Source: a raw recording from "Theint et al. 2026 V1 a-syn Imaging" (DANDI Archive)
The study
Lewy body dementias involve alpha-synuclein aggregates in cortical neurons and impaired visual perception. The authors injected primary visual cortex (V1) of Thy1-jRGECO1a mice with alpha-synuclein pre-formed fibrils, which seed aggregates, or a control solution, and imaged the awake mice through a cranial window over the following months.

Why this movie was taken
It is one of many recordings of spontaneous and visually evoked activity. Mouse 306, awake and head-fixed, faces a black screen 2 months after injection; which injection it received is not stated. Two-photon imaging of upper-layer V1 shows jRGECO1a, a red calcium indicator that brightens in neurons and their processes when they fire; it does not report aggregates. Left: fluorescence. Right: rise above baseline (dF/F, black 0%, white +86%) in the same field; its faint flickering grain is photon noise. Pixels are 1.1 µm, so each panel is about 0.41 mm wide. The clip is a 59.6 s excerpt of a 10 Hz recording, with 4 raw frames averaged per frame (0.4 s), so fast events are blurred. Frames were rigidly aligned; motion in depth remains. The baseline is each pixel's 30th percentile within this clip, and dim pixels are damped. No stimulus times are given.

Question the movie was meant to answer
Which neurons are active without a visual stimulus, how often, and how is activity distributed across the field and over time?

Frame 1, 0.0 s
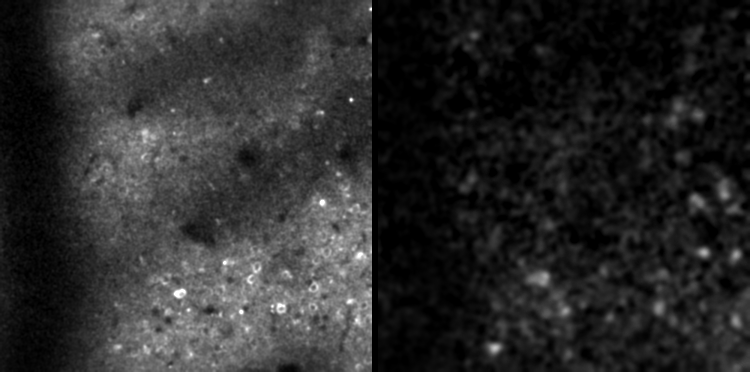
The tissue is upper-layer V1 of an awake mouse, where Thy1-driven jRGECO1a labels mainly excitatory pyramidal neurons. When one of these cells fires, voltage-gated channels admit calcium, and the indicator brightens quickly, then fades as calcium is cleared. In Thy1-jRGECO1a mice the fade is fast: its half-time in V1 was 0.11-0.18 s under light anaesthesia (PMC6181368), so a brief burst can be nearly gone one 0.4 s frame later. Ring-shaped somata, whose nuclei largely exclude the indicator, sit in a haze of labelled dendrites and axons, the neuropil. Round dark gaps are probably vessels in cross-section or unlabelled cells, and the broad dim bands are probably shadows of surface vessels. The few solid bright bodies show high resting fluorescence, from indicator load or calcium, which alone does not mean firing.

With only a black screen in view, activity should come largely from recurrent cortical input and from arousal or movement signals. The recording asks which cells fire, how often, and whether together; seeded alpha-synuclein could alter that balance, but this mouse's injection is unstated.

At the start the network is moderately active. A dozen or more soma-sized spots stand above baseline, mostly in the cell-rich region away from the dark margin, and the neuropil there is also raised, by about 8% of its typical level, against 1-3% near the dark margin and in the vessel shadow. That pattern suggests regional shared input rather than a few isolated cells. The shadowed tissue looks quiet, but poor signal there could hide activity. One frame cannot show whether these transients are rising or decaying.

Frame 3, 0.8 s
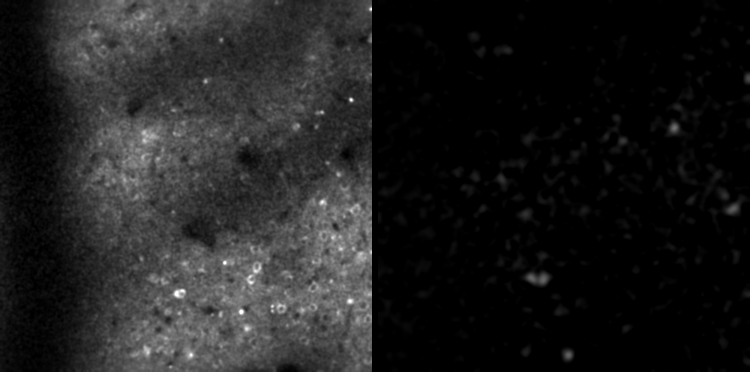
Most of the activity present at the start has ended. Several spots at the far side of the cell-rich region and one at its lower margin were already faint by 0.4 s, and the neuropil falls across the whole field by 0.8 s, to about 6% below its typical level. This fits small calcium transients being cleared quickly once shared input stops, without recurrent input drawing in the wider network.

A tight pair of spots beside the brightest soma behaves differently, staying active in place to a peak near 0.4 s and weakening by 0.8 s. That is a credible transient, probably from a burst of spikes renewed over several hundred milliseconds. The lobes are about 12 µm apart. The nearer to the brightest soma leads slightly at 0.0 s and the farther one at 0.4 s, which leans toward two neighbouring pyramidal cells rather than the cytoplasmic rim of one. A small spot near the lower margin also rises by 0.4 s and persists weakly.

The field-wide drop is probably real. Compact bright bodies and dark nuclei keep their contrast while the neuropil dims, so there is no sign that the brain shifted in depth or that the illumination fell.

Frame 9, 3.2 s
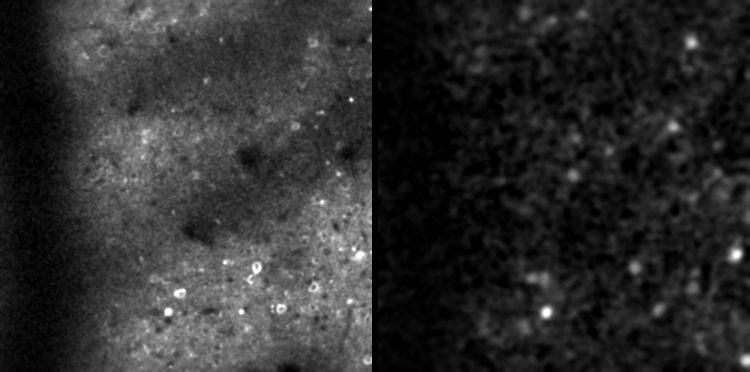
After about a second of near-silence, the network enters a more active spell in which small, changing groups of neurons fire. At 2.0 s two isolated somata flash and are back near baseline by 2.4 s. A different set then appears on the far side of the field, away from the dark margin. Two of its ring-shaped cells stay raised to 3.2 s, while a third, nearer the middle, peaks at 2.4 s and weakens over the next 0.8 s. By 3.2 s a soma below the earlier pair and another at the far edge dominate, both having begun to rise by 2.8 s, so their spikes probably continue for most of a second.

This staggered recruitment argues against one synchronous volley. The diffuse neuropil also brightens by 2.8-3.2 s, reaching 4-9% above its typical level and most on the far side, perhaps from shared recurrent or arousal-related input. Vessel gaps and compact resting bodies hold their contrast meanwhile, so the flashes at 2.0 s are more likely brief firing, cleared within one frame, than cells moving into focus.

At 2.8 s the pair's lobe farther from the brightest soma dominates, slightly favouring two cells.

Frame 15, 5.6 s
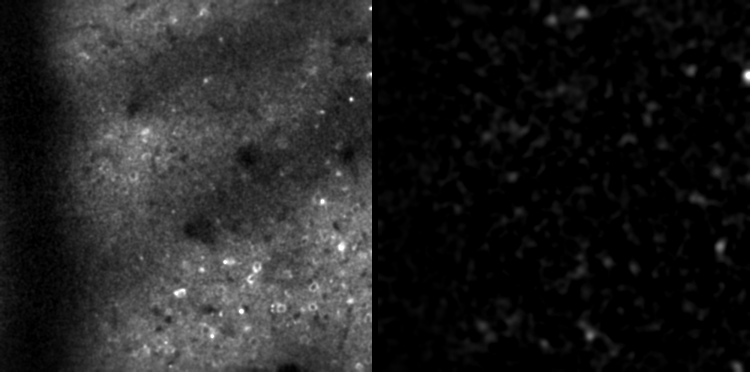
The active spell winds down through changing small groups of cells, and by 5.6 s most of the field is near baseline. The neuropil peaks at 3.6 s, 5-11% above its typical level and highest on the far side, then falls sharply by 4.0 s and stays low, as if shared input had been withdrawn. One ring-shaped soma in the cell-rich region peaks at 3.6 s and fades by 4.0 s. The two cells that dominated at 3.2 s leave at different rates: the lower soma falls by about a third at 3.6 s and is back to its dim resting body by 4.0 s, while the far-edge cell declines stepwise from 3.2 to 4.0 s and is lost by 4.4 s. Since calcium clears from these neurons within a few hundred milliseconds, the slower decline probably includes a tail of further spikes.

In the pair beside the brightest soma, the nearer lobe now brightens at 3.6 s as the farther one fades, so the two trade places within a second. This strengthens the case for two cells.

At 4.4 s a sparser set of spots appears, including one near the lower margin, and most weaken by 4.8 s. Another spot high on the far edge emerges around 4.8 s and remains bright through 5.6 s. Sustained firing would explain it, but its position at the image border makes motion a rival explanation.

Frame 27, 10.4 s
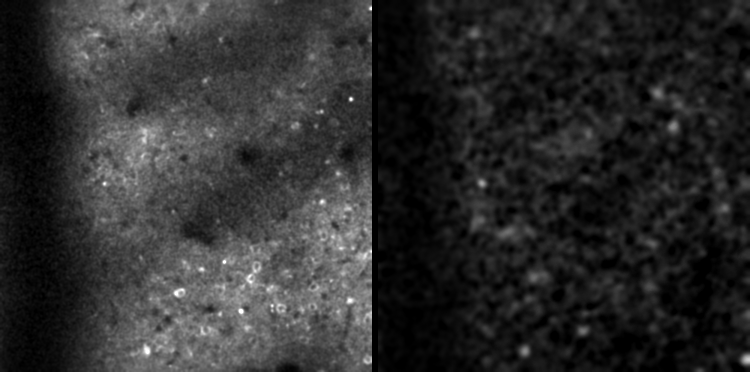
Firing stays sparse for about four seconds, then the network brightens broadly at 10.4 s. At 6.0 s two somata in the cell-rich and far-side tissue flash strongly and fade over the next 0.4-0.8 s. The high far-edge spot wanes stepwise after 5.6 s, is quiet by 6.8 s, and returns more weakly from 7.2 to 8.8 s, which looks like a second spell of firing rather than one motion step. A ring-shaped soma in the vessel-shadowed band emerges at 8.0 s, is weaker at 8.8 s and is near baseline by 9.6 s. Its slow decline, over more than a second, outlasts clearance of a single burst and probably reflects waning spikes. Shadowed tissue is therefore dim rather than silent.

The neuropil sinks to one of its lower levels at 9.6-10.0 s. At 10.4 s it then climbs by 10-12% of its resting level in every region at once, shadowed and unshadowed, while scattered somata brighten from near the dark margin to the far side. Shared recurrent or arousal-related input to many dendrites and axons could explain this. In V1, neuropil fluctuations are known to be coherent over at least 200 µm (PMC5519560). Compact bright bodies do not brighten with the neuropil and the vessel gaps do not move, which argues against depth motion or a change in illumination.

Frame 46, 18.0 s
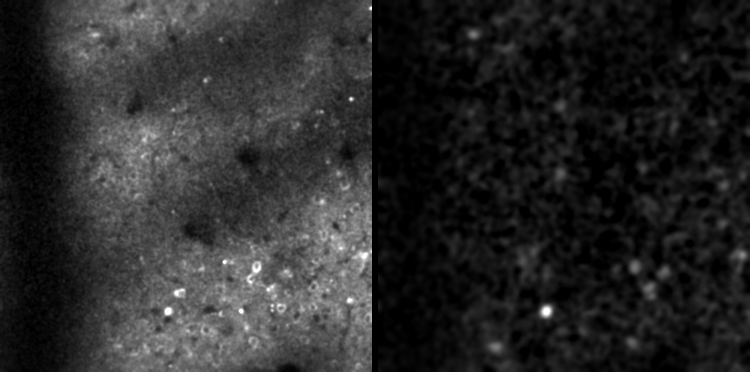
The broad brightening grows to a peak at 10.8 s, one of the strongest population events so far, then collapses by 11.6 s and gives way to sparse firing in changing small groups. At 10.8 s the neuropil stands 10-15% above its typical level in all regions and about twenty soma-sized spots are raised together. Somata known at rest only as dark nuclei near the lower margin gain bright rims around those same nuclei, as expected when cytoplasm fills with calcium, so these are recruited cells rather than cells shifting into view.

The strongest ring responses follow at 11.2 s, in a far-side ring and in the upper ring of a bright touching pair, 0.4 s after the neuropil peak; perhaps the shared input outlasts its own peak in a few well-driven cells. The upper ring is active again at 12.4-13.2 s, more weakly at 14.0-14.4 s, and at 17.6-18.0 s alongside close neighbours, while its lower partner stays flat.

A solid body below the brightest soma fires at 12.0 and 13.2 s and returns strongly at 17.6-18.0 s. Others take single turns, including a lower-margin soma at 13.2-14.0 s and a far-edge soma at 14.8 s. A second broad neuropil rise, lasting one frame at 16.4 s, is largest near the dark margin, so shared input does not always reach the field evenly.

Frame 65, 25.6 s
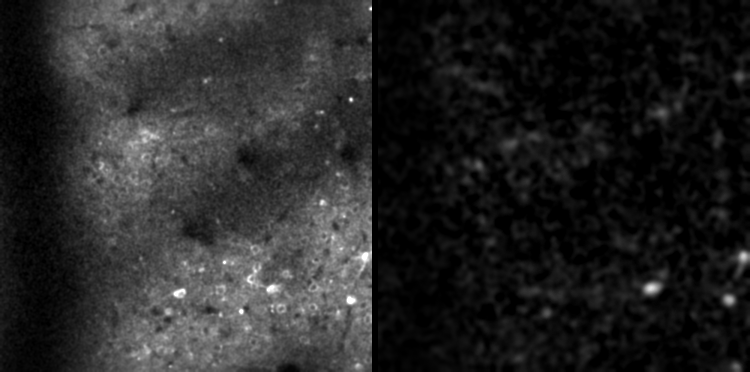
The network keeps firing in small, changing groups, and neighbouring cells are recruited together for several seconds. A soma beside the bright touching pair, modest at 20.4-20.8 s, stays strongly raised from 22.0 to 24.0 s and is again among the strongest at 25.6 s. The pair's upper ring joins it in separate peaks at 22.4, 23.6 and 24.4 s, and a thin process between them brightens with the joint peaks. The ring dips between peaks while the neighbour holds, and the ring is near baseline by 25.6 s. The two probably share input, yet each cell's own drive still matters; the pair's lower ring shows no comparable rise.

The solid body that dominated at 18.0 s stays bright until 19.6 s, about two seconds from its onset, fades by 20.4 s to a dim body in the same place, and fires again at 24.0-24.8 s. So long a plateau needs repeated spikes, because this indicator would clear within a few hundred milliseconds.

At 18.8 s neuropil rises by about 13% near the dark margin but not in the cell-rich region, while a shadow cell flashes, so input can be regional. Broader rises follow at 22.4 and 24.0 s. At 25.6 s two far-edge somata brighten, one with an attached process, perhaps a dendrite sharing its calcium rise.

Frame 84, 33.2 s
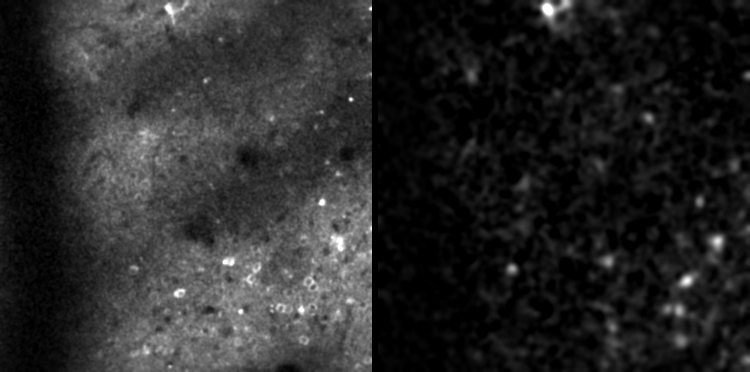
The network quietens by 26.8-27.6 s, then re-engages through changing groups of neurons and two broad rises separated by a sudden silence. At 28.0 s a local trio fires beside the dark margin, far from the cell-rich region, while one ring flashes near the lower margin. One of the trio fires again at 29.2 s. The neuropil then brightens, reaching about 8% above its typical level in the cell-rich and far-side tissue at 30.0 s, with some twenty somata raised.

At 30.4 s all of this stops. The neuropil drops about 10% below its typical level everywhere and almost no cell stands out, the deepest silence so far. By 31.2 s neuropil and many somata are raised again, including the solid body below the brightest soma and a far-edge soma. Compact bright bodies stay steady through the dip, so the silence is probably a brief, field-wide withdrawal of input rather than lost focus or light.

The touching pair's upper ring follows this sequence: raised at 30.0 s, quiet at 30.4-30.8 s, raised again at 31.2-32.8 s and quiet by 33.2 s. A far-side soma stays raised from 31.2 to 32.4 s. The strongest signal at 33.2 s is a new upper-edge body with attached processes, as expected if a large burst fills soma and dendrites with calcium.

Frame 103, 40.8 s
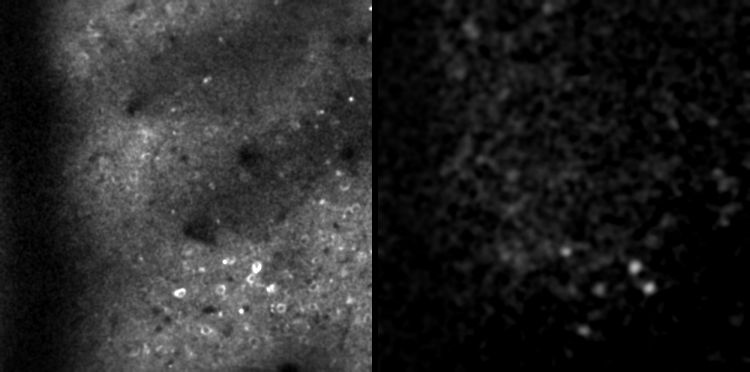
The network settles into one scattered group of cells for about five seconds, then hands over to others. From 33.2 to 38.4 s the upper-edge body, a soma beside the dark margin, a ring in the upper vessel-shadowed band and a solid soma at the shadow's far-side border are active on and off together. The upper-edge body is strong to 34.8 s, dips at 35.2-36.0 s, and peaks again at 36.4-36.8 s. The dark-margin soma, bright from 33.6 s, does not simply fade: it peaks again at 35.6, 36.4 and 37.2 s before reaching baseline by 39.2 s. Such repeated peaks need renewed spiking. The first three cells co-vary, which suggests a shared drive reaching cells more than 60 µm apart.

A different set is largely silent meanwhile. The touching pair's upper ring rises only weakly at 34.4 s, and its neighbour and the solid body below the brightest soma contribute little. Nearby vessels and compact bodies keep their places, so this looks like a change in which cells fire, although a very small depth change is not excluded.

A ring in the shadow near the far edge is active through much of this time and peaks at 38.8 s, fading by 40.8 s. At 39.2 s many other somata fire together, led by one near the far edge, and the ring's neighbour joins. By 40.8 s the upper ring and that neighbour are active together. Neuropil is then raised near the dark margin but lowered in far-side tissue, so input differs between regions.

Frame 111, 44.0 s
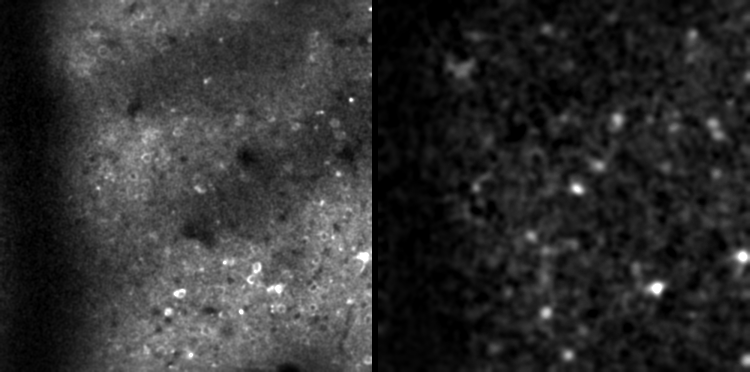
A sustained burst in one neuron gives way to a brief lull, then activity scattered across the field. The touching pair's upper ring, already active at 40.8 s, holds a steady rise to 41.6 s and then climbs to a strong peak at 42.0-42.4 s. Staying raised for nearly two seconds means repeated spikes adding calcium as fast as it is cleared. Its neighbour drops out by 41.2-41.6 s and returns with the ring at 42.4 s, so the two are sometimes driven together but shared input does not fix each cell's firing. The ring is weak by 42.8 s and quiet by 43.2 s, a steep fall that matches the fast clearance expected of this indicator once spiking stops.

Neuropil rises mainly in the shadow, cell-rich and far-side tissue at 42.4 s, then sinks to 6-9% below its typical level at 43.2 s. At 44.0 s it jumps by 10-14% of its resting level in all regions as about twenty somata light up, including in the vessel shadow, fitting shared input. Vessel gaps, dark nuclei and compact bodies keep their contrast across that step, so the new rings and solid bodies are probably recruited cells filling with calcium rather than cells moving into focus. A far-edge soma with a process was already rising at 43.6 s and is among the strongest at 44.0 s.

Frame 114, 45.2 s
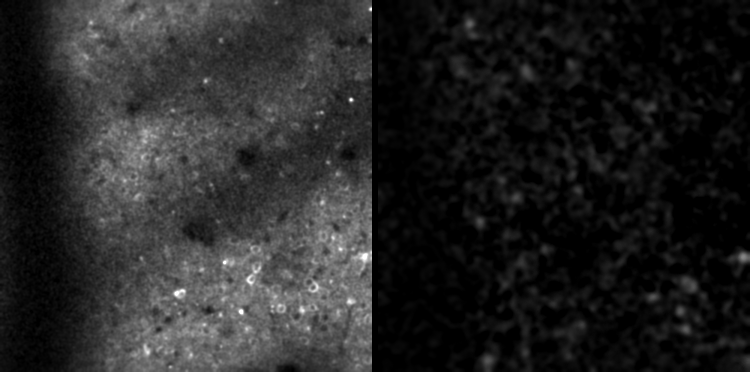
The scattered activity winds down within about a second, and by 45.2 s the network is back at its typical resting level, so the broad recruitment at 44.0 s did not become sustained population firing. The neuropil itself lingers, still 3-9% raised at 44.8 s and highest in the vessel shadow, before reaching baseline at 45.2 s. Because this indicator clears within a few hundred milliseconds, that tail implies input continuing for most of a second rather than one volley.

The cells leave at different rates. The far-edge soma with a process drops by 44.4 s and then levels off, still raised at 45.2 s, so it probably keeps firing at a lower rate after its burst. A solid body at the edge of the vessel shadow stays strong at 44.4 s, halves by 44.8 s and is near baseline by 45.2 s. The solid body near the touching pair falls early, losing about half its signal by 44.4 s and the rest by 44.8 s, close to plain clearance after one burst.

A soma toward the dark margin flashes at 44.8 s and is faint by 45.2 s, as expected of a brief burst. Resting rings near the touching pair become easier to see as their neighbours dim, with vessels and compact bodies unmoved.

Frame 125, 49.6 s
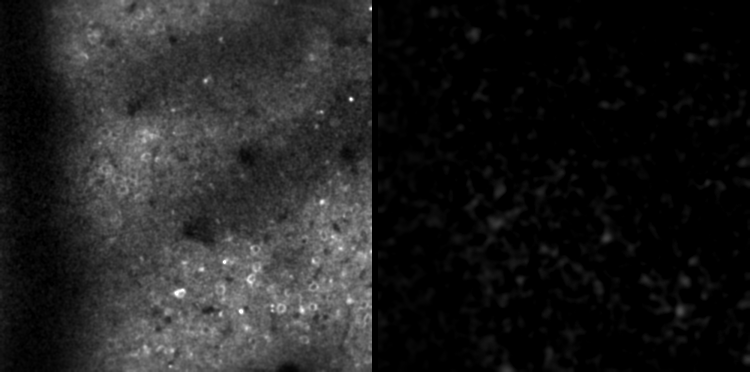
Brief bouts of local firing follow one another, and then most neurons fall quiet. At 45.6 s neuropil rises again by 4-9%, most on the far side, with several far-side and cell-rich somata. At 46.0 s the touching pair's upper ring and the solid body beside it brighten strongly together, with a thin process between them, while the lower ring shows no comparable rise. Both are near baseline by 46.8 s. The upper ring remains visible afterward, which supports a real transient and probably shared local input; the quick end is what clearance predicts.

By 46.4-46.8 s activity has moved to far-side somata and one in the lower far corner, as neuropil there rises modestly. A lower-margin soma and the corner cell remain raised at 47.2 s, probably through continued spiking. A far-edge soma fires strongly at 47.6 s and is gone by 48.0 s, when neuropil has fallen to about 5% below its typical level. Another far-edge soma then peaks at 48.4 s and fades by 49.2 s, alongside a modest rise in the upper ring at 48.4 s.

At 49.6 s the network is nearly silent: hardly any soma stands out and neuropil is about 4% below its typical level in every region. Compact bodies keep their brightness, so the low signal probably reflects little firing.

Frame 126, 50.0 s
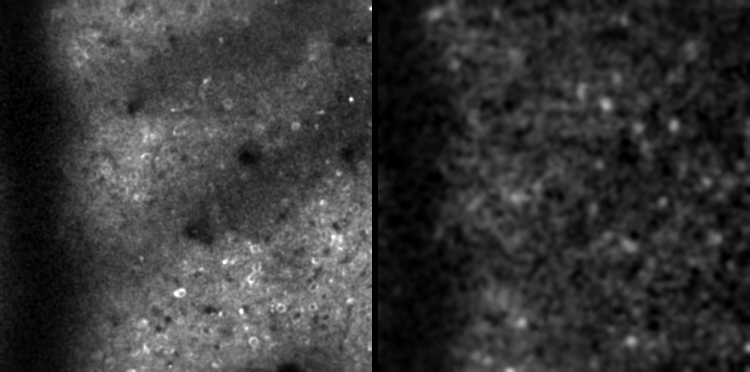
The network moves from near-silence to a broad, modest rise within one 0.4 s frame, a faster step than at 10.4 and 44.0 s. Neuropil climbs from about 4% below its typical level to 12-14% above it beside the dark margin, in the vessel shadow and in the cell-rich region, and to about 7% above it on the far side, while the round dark gap in the shadow stays low. Shared recurrent or arousal-related input reaching many dendrites and axons at once would produce such a rise, and jRGECO1a responds quickly enough to show it.

The individual cells respond only modestly. The strongest spots, two in or near the vessel shadow and one near the lower margin, coincide with ring-shaped somata that were barely visible at 49.6 s, as expected when cytoplasm brightens around an unlabelled nucleus. The usual strong responders, including the touching pair's upper ring, do not stand out. The rise is thus carried mainly by neuropil, more like widespread subthreshold or axonal input than a volley of somatic bursts.

Compact bright bodies keep their brightness and the vessels and nuclei keep their contrast, so neither a depth shift nor a surge of illumination explains it. One frame cannot show how long the input lasts.

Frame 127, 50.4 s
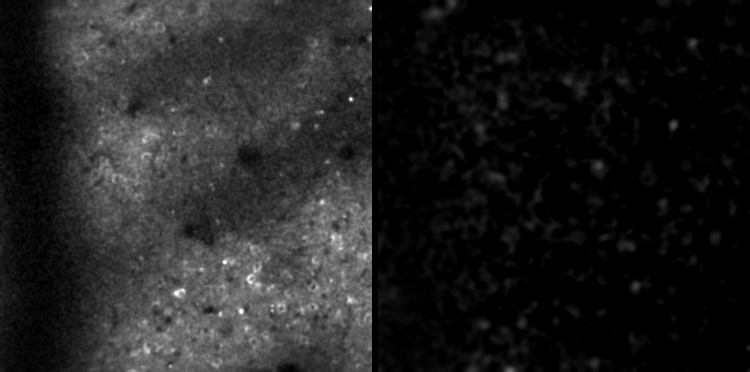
The broad rise lasts only one frame. By 50.4 s the neuropil is back 2-8% below its typical level, lowest on the far side, much as it was at 49.6 s. So brief a signal is compatible with calcium: in Thy1-jRGECO1a mice somatic signals in V1 halve in 0.11-0.18 s (PMC6181368), so after 0.4 s only a fifth or less of a burst should remain, and fine dendrites and axons may clear faster still. The likeliest reading is a short, field-wide pulse of input, over within a few hundred milliseconds, that recruited few somata to sustained firing. A signal fall from motion is less likely, because vessels, dark nuclei and compact bright bodies look the same in the frames before, during and after.

The cells fit that reading. Most of the rings seen at 50.0 s sink back toward their dim resting outline, including the one in the shadow, as their cytoplasmic calcium falls. One soma in the shadow near the far side is the exception: it dims by about half but remains raised in place, so it probably keeps firing weakly after the pulse.

What drove the pulse cannot be told from fluorescence alone; a twitch or brief arousal signal is a guess.

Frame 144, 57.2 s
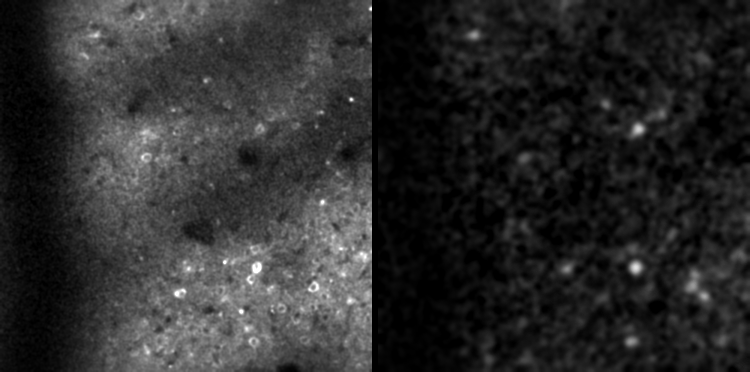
The network keeps passing activity between small groups, then recruits more widely at 57.2 s. A far-edge soma fires at 51.2 s and two solid bodies near the lower margin at 51.6 s; these fade by 52.0-52.8 s as a far-side cluster takes over at 52.0-52.4 s, followed by a cell at the upper edge. At 53.2 s the touching pair's upper ring and its neighbour fire together. By 53.6 s activity sits mainly in the upper-edge body and a soma on the dark-margin side of the vessel shadow.

The upper ring is then quiet until 56.0 s and fires in a strong run from 56.4 to 57.2 s, peaking at 56.4 s with a second rise at 57.2 s, so its repeated recruitment continues. It leads the broad recruitment rather than arriving with it. A far-side ring is raised at 54.4-54.8 s, quiet at 56.0 s and raised again at 57.2 s. That cell and an active lower-margin ring were both identifiable at rest, which favours spiking.

Neuropil stays within a few percent of its typical level through most of this stretch, then brightens by 4-9% across the field at 57.2 s, most on the far side, probably through shared recurrent or arousal-related input. A ring newly bright in the vessel shadow fits recruitment, since the vessels and compact bodies around it are unchanged.

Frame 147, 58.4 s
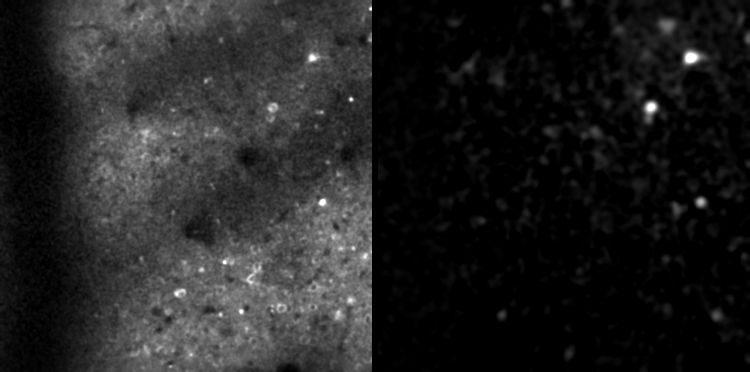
The broad recruitment at 57.2 s breaks up, and activity passes to a few neurons in and around the vessel shadow. The neuropil is still modestly raised in the shadow, cell-rich and far-side tissue at 57.6 s, then falls through 58.4 s, as if shared input were withdrawn. A far-edge soma and another below it are bright at 57.6 s and weaken over the next 0.8 s. A soma on the dark-margin side of the shadow, one of the strongest at 57.6 s, also fades over the next 0.8 s. These stepwise fades, slower than clearance alone, suggest bursts tailing off rather than stopping at once.

A ring-shaped soma in the shadow begins rising at 58.0 s and is strong by 58.4 s. A solid soma at the shadow's far-side border, already visible at rest, climbs similarly, making spiking plausible in both. A body with a short process near the upper far corner is already faintly raised at 57.6 s, strong at 58.0 s and stronger at 58.4 s; that graded climb in place fits accumulating calcium from repeated spikes.

The touching pair's upper ring loses its response within 0.4 s of 57.2 s. Its abrupt silence is consistent with spiking that stops and calcium that clears in a few hundred milliseconds, while its unresponsive lower partner and nearby rings keep their resting appearance.

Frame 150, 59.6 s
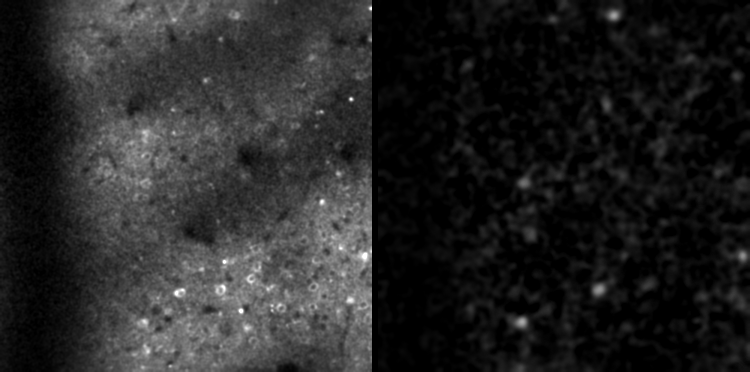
The last strong responses end within about a second, leaving the network sparsely active. The solid soma at the shadow's far-side border stays raised at 58.8 s, then nears baseline at 59.2 s while remaining visible in place, probably a burst with a short tail. The body with a process halves by 58.8 s and is nearly lost by 59.2 s. The shadow ring keeps only about a quarter of its response at 58.8 s and none at 59.2 s, close to the plain clearance expected in this indicator once spiking stops; its outline fades with it because the ring is bright only while its cytoplasm holds calcium.

Different cells then stand out: a ring at the upper edge and a far-edge soma from 59.2 s, and two cells in the lower cell-rich region by 59.6 s. The far-edge soma has fired repeatedly before. The others brighten from a dim resting state while vessels and compact bodies stay put, so brief firing is the likelier reading, though a small depth change cannot be excluded for any single cell. Neuropil rises only faintly.

Across this minute, activity was sparse and shifting, with some cells recruited more than ten times and others once or twice; exact spike counts and fine synchrony remain uncertain.

